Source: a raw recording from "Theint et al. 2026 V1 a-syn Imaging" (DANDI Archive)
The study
Thy1-jRGECO1a mice received alpha-synuclein pre-formed fibrils, which seed aggregates, or a control solution in primary visual cortex (V1). They were imaged awake through a cranial window over the following months to ask how cortical alpha-synuclein pathology affects spontaneous and visually evoked neuronal activity.

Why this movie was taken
It is one recording of many, not chosen for its content. Head-fixed mouse 594, upper layers of V1, 6 months after injection; the file does not say which injection. jRGECO1a brightens in neurons and their processes when they fire; it does not report aggregates. Left: fluorescence, fixed contrast. Right: dF/F of the same field against each pixel's 30th percentile, black 0% to white +64%; faint flickering grain is photon noise. By protocol, gratings in one of 8 directions were shown to the opposite eye for 1 s, with 3 s gray between; onsets and directions are not in the file. The clip runs 0 to 59.6 s in 150 frames, each averaging 4 raw frames (10 Hz), so fast events are blurred. Pixels 1.1 µm. Frames are rigidly aligned; motion in depth and bleaching are uncorrected. Orientation may be rotated or mirrored.

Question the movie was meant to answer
Which neurons or processes in this field change in fluorescence while gratings are shown, when, and how strongly?

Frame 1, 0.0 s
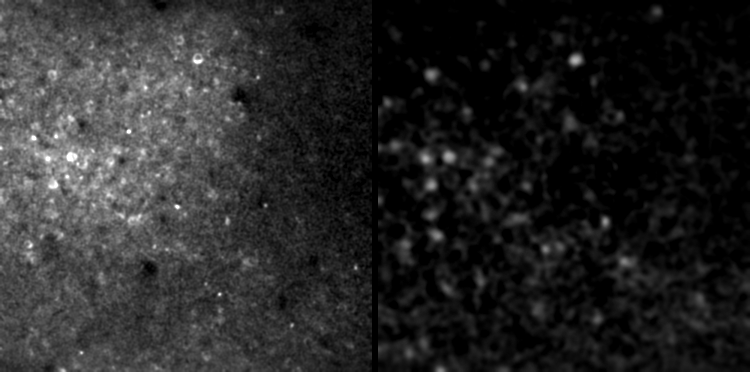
This is a patch of upper-layer mouse V1 in which excitatory neurons, the main cells expressing from Thy1 lines, carry jRGECO1a. Spikes open voltage-gated calcium channels, calcium binds the sensor, and a cell brightens within tens of milliseconds. After firing stops it fades quickly: the half-decay is about 0.11 to 0.18 s in anesthetized Thy1-jRGECO1a mice [PMC6181368], so most of a brief response can be gone one frame later. Retinal signals reach these neurons through the thalamus and layer 4, and local excitation and inhibition shape their replies. In healthy V1 many respond to only some grating directions, so each stimulus should recruit a sparse, changing subset over ongoing activity linked to arousal and running. The study asks whether seeded alpha-synuclein alters this balance; this mouse's injection is unknown, so nothing here can be attributed to pathology.

At the start, a sparse minority of neurons already holds raised calcium. A few soma-sized spots, including two neighbours in the brightest part of the field and an isolated ring-shaped cell, stand well above their own baselines, while most of the tissue stays near zero. The ring fits sensor kept in cytoplasm around a dimmer nucleus. Diffuse glow between somata is probably neuropil, and the dark gaps are probably vessels. Without stimulus times, these cells could be answering a grating or firing spontaneously. The dim flank has too little signal to be called silent.

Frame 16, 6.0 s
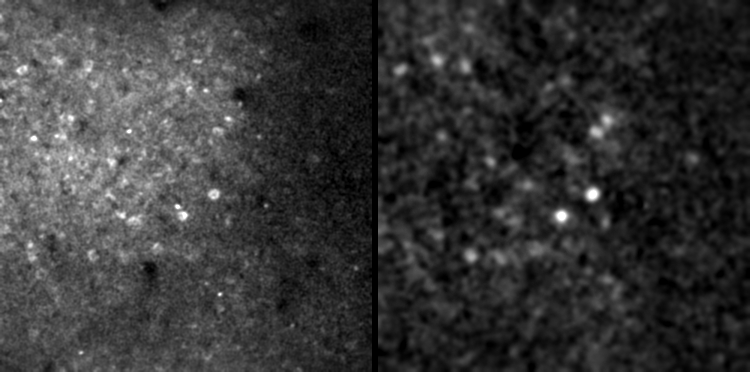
Activity passes from one small set of neurons to another, with a near-quiet spell between. The isolated ring-shaped cell first climbs to the top of the dF/F scale at 0.4 s, so it was still recruiting spikes, then fades to baseline by 2.0 s; the starting neighbours lose most of their signal by 0.8 s. At 1.6 s a lower-border neuron and another near the bright flank's lower edge fire briefly. By 3.2 to 3.6 s few somata stand out. A cell at the bright flank's outer edge appears at 4.0 s, peaks near 4.8 s and is fading by 6.0 s. Another, lower in the field, builds from 4.0 to 5.2 s, dips at 5.6 s and jumps to the top of the scale at 6.0 s, which fits two bouts of spiking with calcium cleared between them. Its equally bright neighbour had signalled more weakly at 0.8 and 1.6 s, so it is re-recruited, and a pair beside the dark gap joins them.

Diffuse signal also jumps between 5.6 and 6.0 s. Shared neuropil input from a grating or arousal could explain this. Several tiny, persistently bright spots barely register in dF/F; they show that brightness alone does not mean firing, and their steadiness gives no sign of a depth shift.

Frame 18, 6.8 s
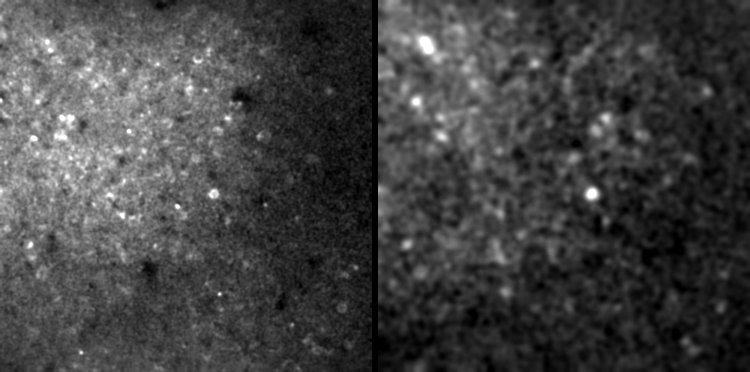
Recruitment shifts again, from a scattered set of neurons at 6.4 s to a group in the bright flank by 6.8 s. Of the two strongest cells at 6.0 s, one dims at 6.4 s and is near its surroundings by 6.8 s, as expected if its spiking stopped and calcium was cleared. The other stays at the top of the scale, so it is probably still firing. Of the pair beside the dark gap, one peaks at 6.4 s and weakens while the other holds its signal. A flank neuron reaches the top of the dF/F scale at 6.4 s and loses most of its contrast by 6.8 s, as two touching spots nearby, probably adjacent somata, brighten in turn.

The diffuse signal seen at 6.0 s had eased slightly by 6.4 s, then rises more strongly around the active flank at 6.8 s, probably local neuropil input. A one-frame loss is what fast calcium clearance should give with this sensor in Thy1 mice, where half-decay is under 0.2 s [PMC6181368], and the tiny persistent spots stay unchanged, so no movement need be invoked. A grating response remains possible but untestable without onsets.

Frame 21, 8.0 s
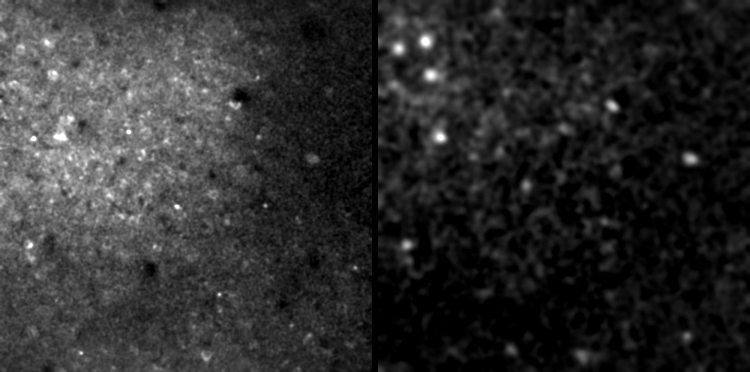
Firing spreads through several neurons while the shared background activity falls away. At the vessel-like gap's edge, two neighbouring somata, one of them from the earlier pair, reach the top of the dF/F scale at 7.2 s. The re-recruited one loses most of its signal by 7.6 s, while its neighbour fades more slowly and is still raised at 8.0 s. A neuron in the dim flank builds from 6.8 s to a strong signal at 7.6 to 8.0 s, as calcium would during repeated spiking, so that flank does hold detectable active cells. Three neurons in the bright flank also stand out more strongly by 8.0 s, near one that stays high throughout.

The long-active central neuron stays at the top of the scale from 6.0 through 7.6 s, then drops to near its surroundings at 8.0 s, along with the diffuse signal across most of the field. With this sensor's fast decay in Thy1 mice [PMC6181368], a plateau near 2 s means repeated spiking, and its sudden end fits spiking that stopped. Waning neuropil input after a grating or an arousal change could explain the diffuse fall. The persistent spots keep their brightness, which argues against a depth shift as the cause.

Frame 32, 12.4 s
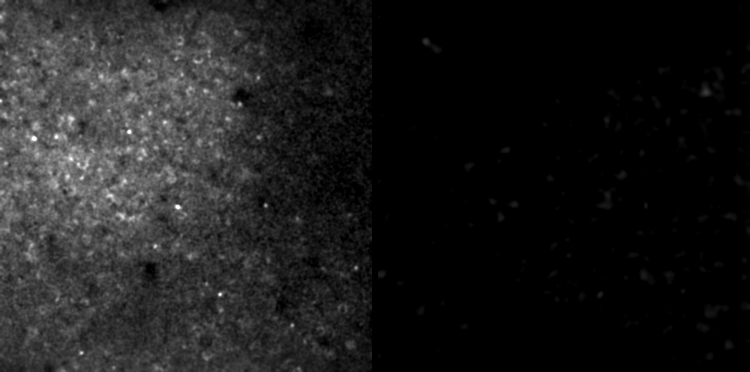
The network goes from a crowded bout to a brief lull, re-recruits a weaker and mostly different set of neurons, then falls quiet. By 8.8 s the strong flank cells and the dim-flank neuron have lost most of their signal, as expected when spiking stops and calcium clears. At 9.6 s a scattered group brightens: two neighbours below the vessel-like gap, several lower somata, and a flank cell that was raised at 8.4 s, dimmed by 9.2 s and now fires again. Most fade by 10.4 s, suggesting short firing. One flank neuron active at 8.0 s returns at 10.8 s, nearly reaches the top of the dF/F scale at 11.2 s and is still raised at 11.6 s; only a trace remains at 12.4 s. A thin oblique line at 11.6 s may be an active dendrite or axon, but it is too brief to be sure.

At 12.0 to 12.4 s nearly the whole field sits at or below baseline. Such a shared fall probably reflects low neuropil input; the persistent spots and the resting cell pattern stay unchanged, so a depth shift is unlikely. Whether the 9.6 s group answered a grating remains unknown.

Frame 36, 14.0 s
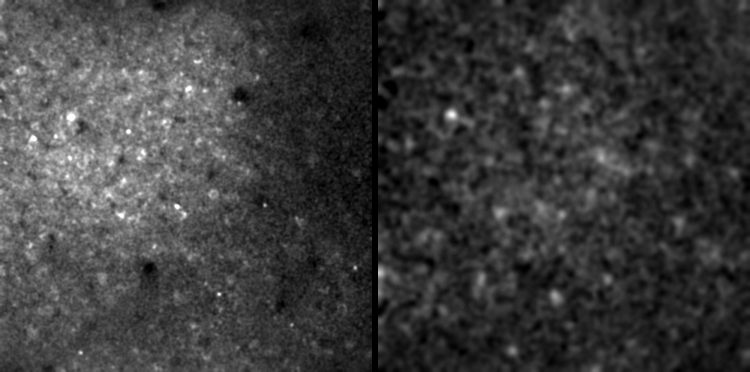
The field climbs out of its lull. Diffuse signal in the bright flank falls to its lowest at 12.8 s, while the dim flank and lower tissue recover first, clearly by 13.2 s, and it covers nearly the whole field by 14.0 s. Shared neuropil input, from a grating or a rise in arousal, could produce this. The pattern of resting somata and the persistent spots stays steady through the fall and the recovery, so this is better read as a change in tissue activity than as a return from a depth shift. The uneven return suggests that different patches receive that input at slightly different times, though two or three frames cannot establish a travelling wave.

Individual neurons still stand out. The ring-shaped central neuron that had fired from 6.0 to 7.6 s is faint at 13.2 s, strong at 13.6 s and much weaker at 14.0 s, when a soma beside a dark gap brightens strongly in its place. This fits brief, successive firing. A faint streak leaving the second soma may be a dendrite.

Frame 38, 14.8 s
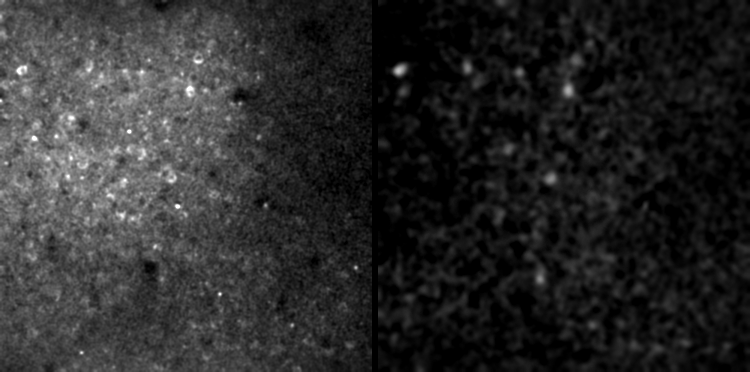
Two neurons fire together and then decline as the diffuse activity collapses. By 14.4 s the soma beside the dark gap has largely faded, while two cells about 200 µm apart in the bright flank, both weak at 14.0 s, reach the top of the dF/F scale. They are the isolated ring-shaped cell active at the start and the outer-edge cell that peaked at 4.8 s, so both are re-recruited. Such a fast rise fits a burst of spikes. Shared visual drive could recruit both, but so could coincidence. By 14.8 s the outer-edge cell stays clearly raised, while the ring cell has lost most of its signal. A neuron near the second keeps its signal as the background falls around it, and a few weaker somata stand out.

Diffuse signal persists at 14.4 s, then falls nearly field-wide by 14.8 s. Reduced neuropil input could explain this, because the resting cell pattern stays the same and the persistent spots dim by no more than about a tenth. The cells that remain bright against the falling background are therefore probably firing.

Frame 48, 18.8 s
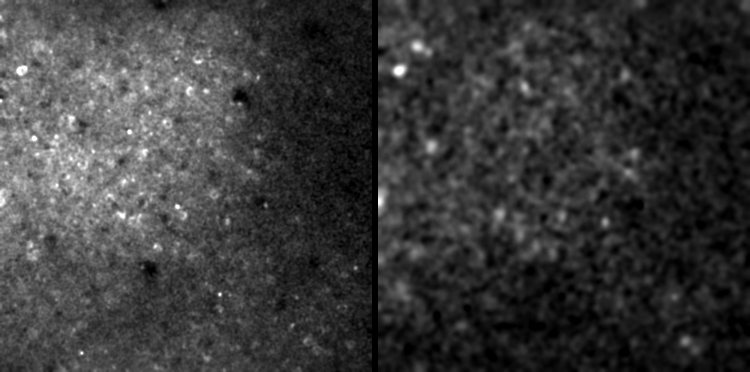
The network drops into another lull, then rebuilds with one neuron firing again and again while others take short turns. The outer-edge flank cell that stayed raised at 14.8 s brightens once more at 15.2 s, then loses most of its signal by 15.6 s, and by 16.0 s nearly the whole field is at or below baseline, probably because neuropil input is low. That cell is back at the top of the dF/F scale at 16.4 s, dips at 16.8 s and stays high from 17.2 to 18.8 s, as calcium would during renewed, repeated spiking. A neuron at the flank's inner edge reaches the top at 16.4 to 16.8 s and has mostly faded by 17.6 s, fitting a short burst. Lower-field somata follow at 17.2 to 18.0 s, a second flank neuron active at 14.8 s returns at 18.0 s, and the ring-shaped central neuron fires at 18.4 s.

By 18.8 s, diffuse signal rises mainly in the bright flank, with new somata beside the sustained cell and at the field's border. This comes 4 to 5 s after the 14.0 to 14.4 s rise, close to the 4 s grating cycle, but one interval cannot establish visual drive.

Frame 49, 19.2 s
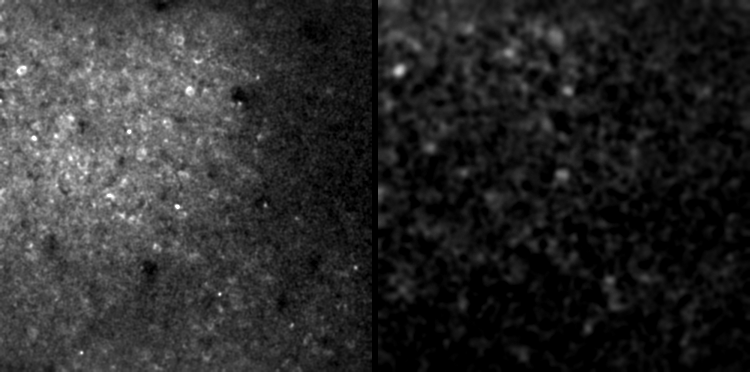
The rebuilt activity collapses within 0.4 s, leaving one neuron clearly active. The sustained flank cell is only somewhat dimmer, so it is probably still firing or has just stopped, with calcium not yet cleared. Its neighbour and the border soma, both strong at 18.8 s, fall to near baseline, and another flank neuron weakens to a modest signal. Two other somata toward the flank's inner edge brighten moderately, one of them as a much clearer ring, and could be newly recruited.

Diffuse signal drops across nearly the whole field, probably as neuropil input wanes after a grating or an arousal change. The fall is fast, but jRGECO1a in Thy1 mice loses half its signal in under 0.2 s once calcium drops [PMC6181368], so one 0.4 s step is enough. The persistent spots and the overall pattern of resting cells do not change, so a depth shift is not needed to explain the neighbours' losses or the newly bright rings.

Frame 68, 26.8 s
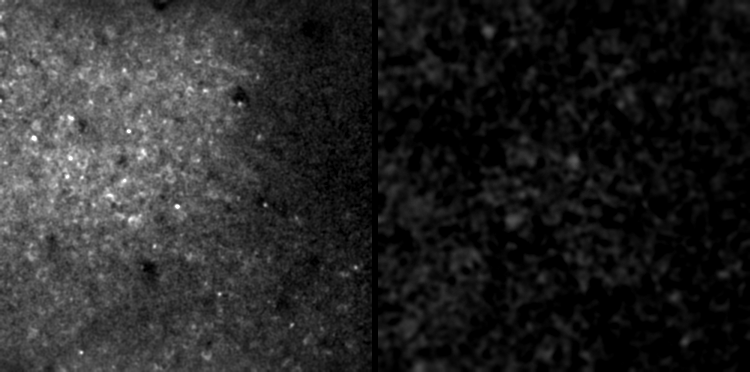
The sustained flank neuron breaks into separate bursts while other cells take short turns, and then the network winds down. That neuron falls to near its surroundings at 19.6 to 20.0 s, is strong again at 20.4 s, dims at 20.8 to 21.2 s, fires once more at 21.6 to 22.0 s and is lost by 22.4 s, so calcium clears between bouts of spiking. At 20.4 s two upper flank neurons, a third farther down the inner flank and two lower-border somata are bright together. The third is the inner-edge neuron that fired at 16.4 s, so it returns one 4 s grating cycle later, and it stays raised to about 22.0 s.

Diffuse signal builds from 22.4 s to a peak at 23.6 s, then collapses at 24.0 s. During the rise two inner-flank neurons fire together at 22.8 to 23.2 s with lower-field somata, as shared visual input could arrange. Grating-driven or arousal-linked neuropil input could raise the background; its peak comes 4.8 s after the 18.8 s one, only loosely near the cycle. A flank soma fires at 25.6 s and two near the flank's lower edge at 26.4 s, and by 26.8 s only weak signals remain.

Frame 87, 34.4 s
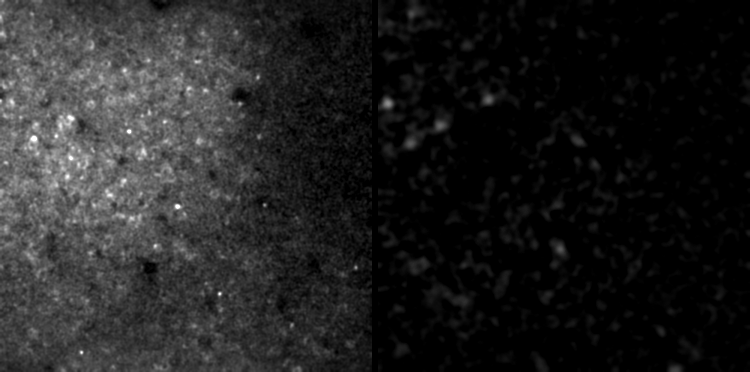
The network goes through two bouts of sparse firing, with a low-signal spell after each. A flank neuron near the vessel-like gap brightens at 28.0 s and peaks at 28.4 s as diffuse signal rises, and a neighbour fires at 28.8 s. By 29.2 s these have dimmed, and two other upper flank neurons and a lower-border soma are raised. A neuron near the flank's lower edge that fired at 26.4 s does so again at 29.6 s, before all fade by 30.0 to 30.4 s, fitting brief spiking and calcium clearance. Two neurons, one high and one low in the outer flank, fire at 31.2 to 31.6 s, and others brighten modestly at 32.0 s. At 33.2 to 33.6 s the outer-edge cell that burst repeatedly around 14 to 22 s and the ring-shaped central neuron, nearly 250 µm apart, stand at or near the top of the dF/F scale together, then both fade. A border neuron takes their place at 34.0 s and has lost half its signal by 34.4 s.

Diffuse signal is low at 30.0 to 30.4 s and again at 34.4 s, with a shallower dip between them at 32.4 s, so the lows alone do not mark a clean 4 s grating cycle. The persistent spots keep their brightness at 34.4 s, which gives no sign of a depth shift.

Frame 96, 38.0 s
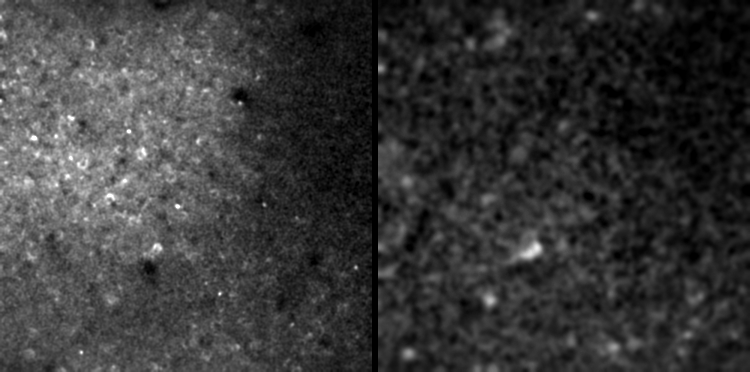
The network sinks into its deepest lull so far, then recovers as a few neurons fire in turn. The weak somata at 34.4 s fade by 35.6 s, and at 36.0 s almost nothing exceeds baseline. By 36.8 s diffuse signal has returned and two widely separated flank neurons are bright. One is the inner-edge neuron that fired from 16.4 and from 20.4 s, so its bursts so far begin close to whole multiples of 4 s apart, as grating responses should. Both have lost most of their signal by 37.6 s, fitting brief spiking. A soma beside the lower dark gap is faint at 37.6 s and strong at 38.0 s, with a tapering process probably belonging to its dendrite. It lies well over 100 µm from the cell that fired beside another gap at 14.0 s, so it is a different neuron. A lower neuron and weaker lower-border somata join it.

Neuropil input from a grating or arousal could drive the recovery. The resting cell pattern and the persistent spots look the same at 36.0 s as before and after, so the lull is probably a real fall in activity rather than a depth shift.

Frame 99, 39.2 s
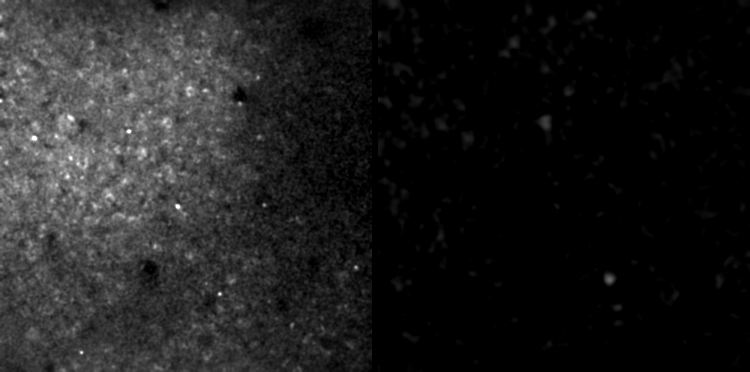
The brief recovery breaks up as neurons fire in turn, then the field drops into another deep low. The soma beside the dark gap fades by 38.4 s and is near baseline at 38.8 s. Its tapering process dims with it, supporting a dendrite of the same cell. The lower neuron instead climbs to the top of the dF/F scale at 38.4 s, probably through a burst, and retains only a weak signal at 38.8 s. Two other flank somata brighten then, but are lost by 39.2 s.

Diffuse signal persists through 38.8 s, then collapses across both flanks within 0.4 s. Neuropil input probably waned: the persistent spots hold their brightness through the fall, and jRGECO1a in Thy1 mice decays fast enough to follow it [PMC6181368]. One lower-field soma, already raised at 38.8 s, still stands out, with a weaker inner-flank cell; both probably still hold calcium from recent spiking. This low follows the 36.0 s one by about 3.2 s, so the diffuse lows alone do not mark a 4 s grating rhythm.

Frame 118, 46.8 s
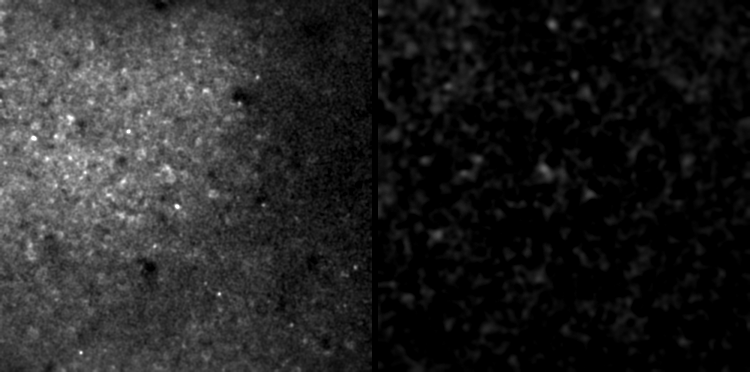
The network climbs out of the 39.2 s low, and single neurons take strong turns over weak, changing background activity. By 40.4 s the lower-field soma has faded, and the inner-edge neuron reaches the top of the dF/F scale, 3.6 s after its 36.8 s burst and so again near one grating cycle. It stays dimmer but raised to 41.6 s, fitting slowing spiking followed by calcium clearance.

At 41.6 s an upper flank ring and several outer-flank somata join it, although diffuse signal is low, so their brightening is not simply shared neuropil glow. The outer-edge flank cell fires at 42.4 s and reaches the top at 42.8 s. The upper ring is raised again at 44.0 s among scattered moderate somata. The ring-shaped central neuron, at the flank's lower edge, brightens at 45.6 s, stands at the top at 46.0 to 46.4 s together with a border soma, and is lost by 46.8 s, when a central cell is only modestly raised.

Diffuse signal peaks weakly near 41.2, 43.6 and 45.6 s, with a marked low at 44.8 s. These swings are quicker than one grating cycle, so ongoing input or arousal probably adds to any visual drive.

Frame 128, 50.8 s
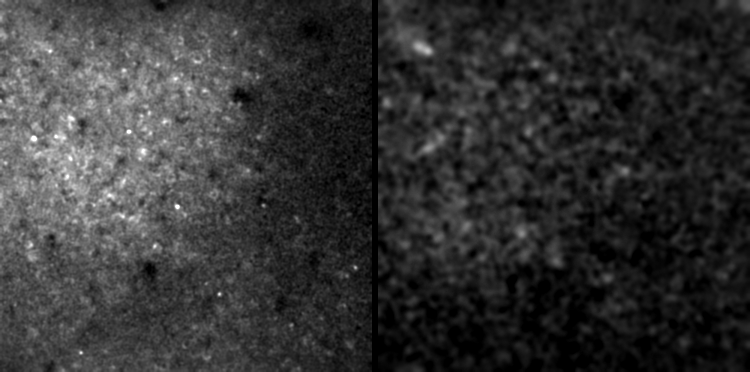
The network fires a brief, nearly synchronous burst, then hands activity to a different set of neurons. The central cell from 46.8 s strengthens slightly by 47.6 s, so it probably was firing, but is lost at 48.0 s. Three widely separated flank neurons then reach the top of the dF/F scale, and a lower-field soma joins more weakly. One of the three is the inner-edge neuron, whose earlier bursts began at 16.4, 20.4, 36.8 and 40.4 s; all are close to whole multiples of 4 s apart, which favours shared visual drive over coincidence for that cell. It outlasts the others at 48.4 s, and by 48.8 s only weak traces remain.

A lower-field soma fires at 49.2 s. The ring-shaped central neuron builds from 48.8 to 50.0 s, four seconds after its 46.0 s peak, while diffuse signal rises and then falls, which favours real firing in that cell. Several lower-flank somata brighten at 49.6 s. At 50.0 s the soma beside the lower dark gap is strong again, 12 s after its 38.0 s response, or three grating cycles.

At 50.8 s these have faded into renewed diffuse signal. An upper-flank spot and an oblique streak, perhaps a dendrite, stand out. The diffuse signal swings up and down faster than a 4 s grating cycle alone would predict.

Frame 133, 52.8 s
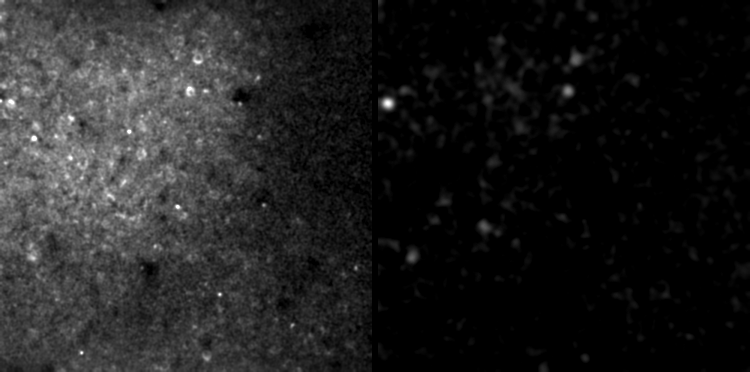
The network ends its diffuse bout with a relay of brief single-neuron responses. The spot and oblique streak from 50.8 s are largely gone by 51.2 s, but a soma-sized spot remains at one end of the streak through 51.6 s, so the streak may have been that cell's dendrite.

Two upper-flank somata are bright at 52.0 s and lost by 52.4 s. A neighbour nearer the field's border fades over 52.0 to 52.8 s. The border neuron beside it, raised at 51.2 to 51.6 s and near its surroundings at 52.0 s, jumps to the top of the dF/F scale at 52.4 s and stays high. This fits two bouts of spiking. A neuron near the vessel-like gap also jumps at 52.4 s and is weaker by 52.8 s, when a lower-border soma falls almost to baseline although its ring persists.

Diffuse signal, renewed at 51.6 s, collapses by 52.8 s, probably as neuropil input wanes, because the persistent spots stay unchanged. The border neuron's signal is not shared glow, since it holds while the background falls.

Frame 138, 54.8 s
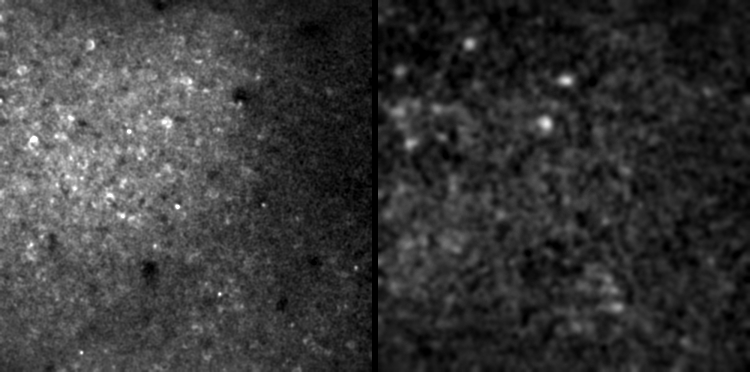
The network drops into a near-complete lull, then rebuilds through brief single-neuron responses before activity rises across the field. At 53.2 s almost nothing exceeds baseline, and even the border neuron is lost within 0.4 s. That is within reach of jRGECO1a in Thy1 mice, which loses half its signal in under 0.2 s [PMC6181368], so its spiking probably stopped as neuropil input fell; the persistent spots stay unchanged.

Weak diffuse signal returns at 53.6 s. The outer-edge flank cell then nears the top of the dF/F scale at 54.0 s and is weak by 54.4 s, fitting a short burst, while a lower-border cell fires strongly. A soma beside a persistent spot takes its turn at 54.4 s and stays raised.

At 54.8 s two inner-flank neurons and a third upper-flank cell jump together, while diffuse signal spreads into the dim flank and lower field. The inner-flank pair are the neurons that fired together at 22.8 to 23.2 s. The gap of 32 s equals eight 4 s grating cycles, as expected if the eight directions come round in the same order and the same one recruits both cells. Arousal may add to the diffuse rise.

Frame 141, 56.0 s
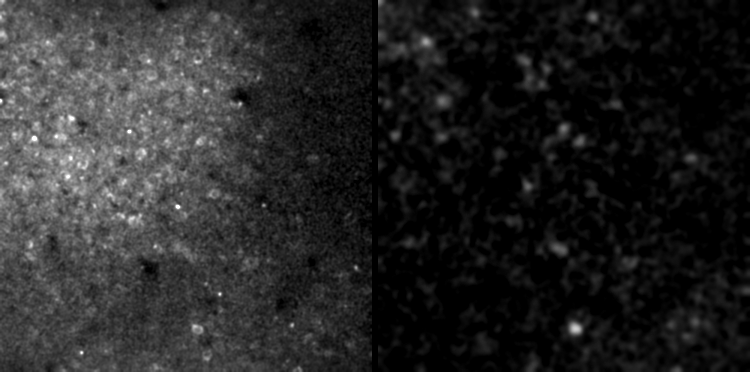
The shared bout breaks up within about a second, and firing passes from the flank to a neuron in the lower field. At 55.2 s the two inner-flank neurons are still raised, one clearly weaker, and the upper-flank cell gains an active neighbour touching it. These cells are near baseline by 55.6 s, fitting short bursts followed by calcium clearance. The lower-field neuron is weakly raised at 55.2 s, reaches the top of the dF/F scale at 55.6 s and remains the strongest cell at 56.0 s. Its ring stays bright while the background falls, so it probably did fire. It had also fired, more weakly, at 23.2 s just after the same inner-flank pair, so the order of recruitment repeats about 32 s later, as a returning stimulus would cause. An outer-flank soma is raised at 55.2 and 55.6 s, then lost.

Diffuse signal eases from 55.2 s and falls nearly field-wide by 56.0 s, probably as neuropil input wanes. The persistent spots keep their brightness, so a depth shift is unlikely, though the weak new somata remain near the noise.

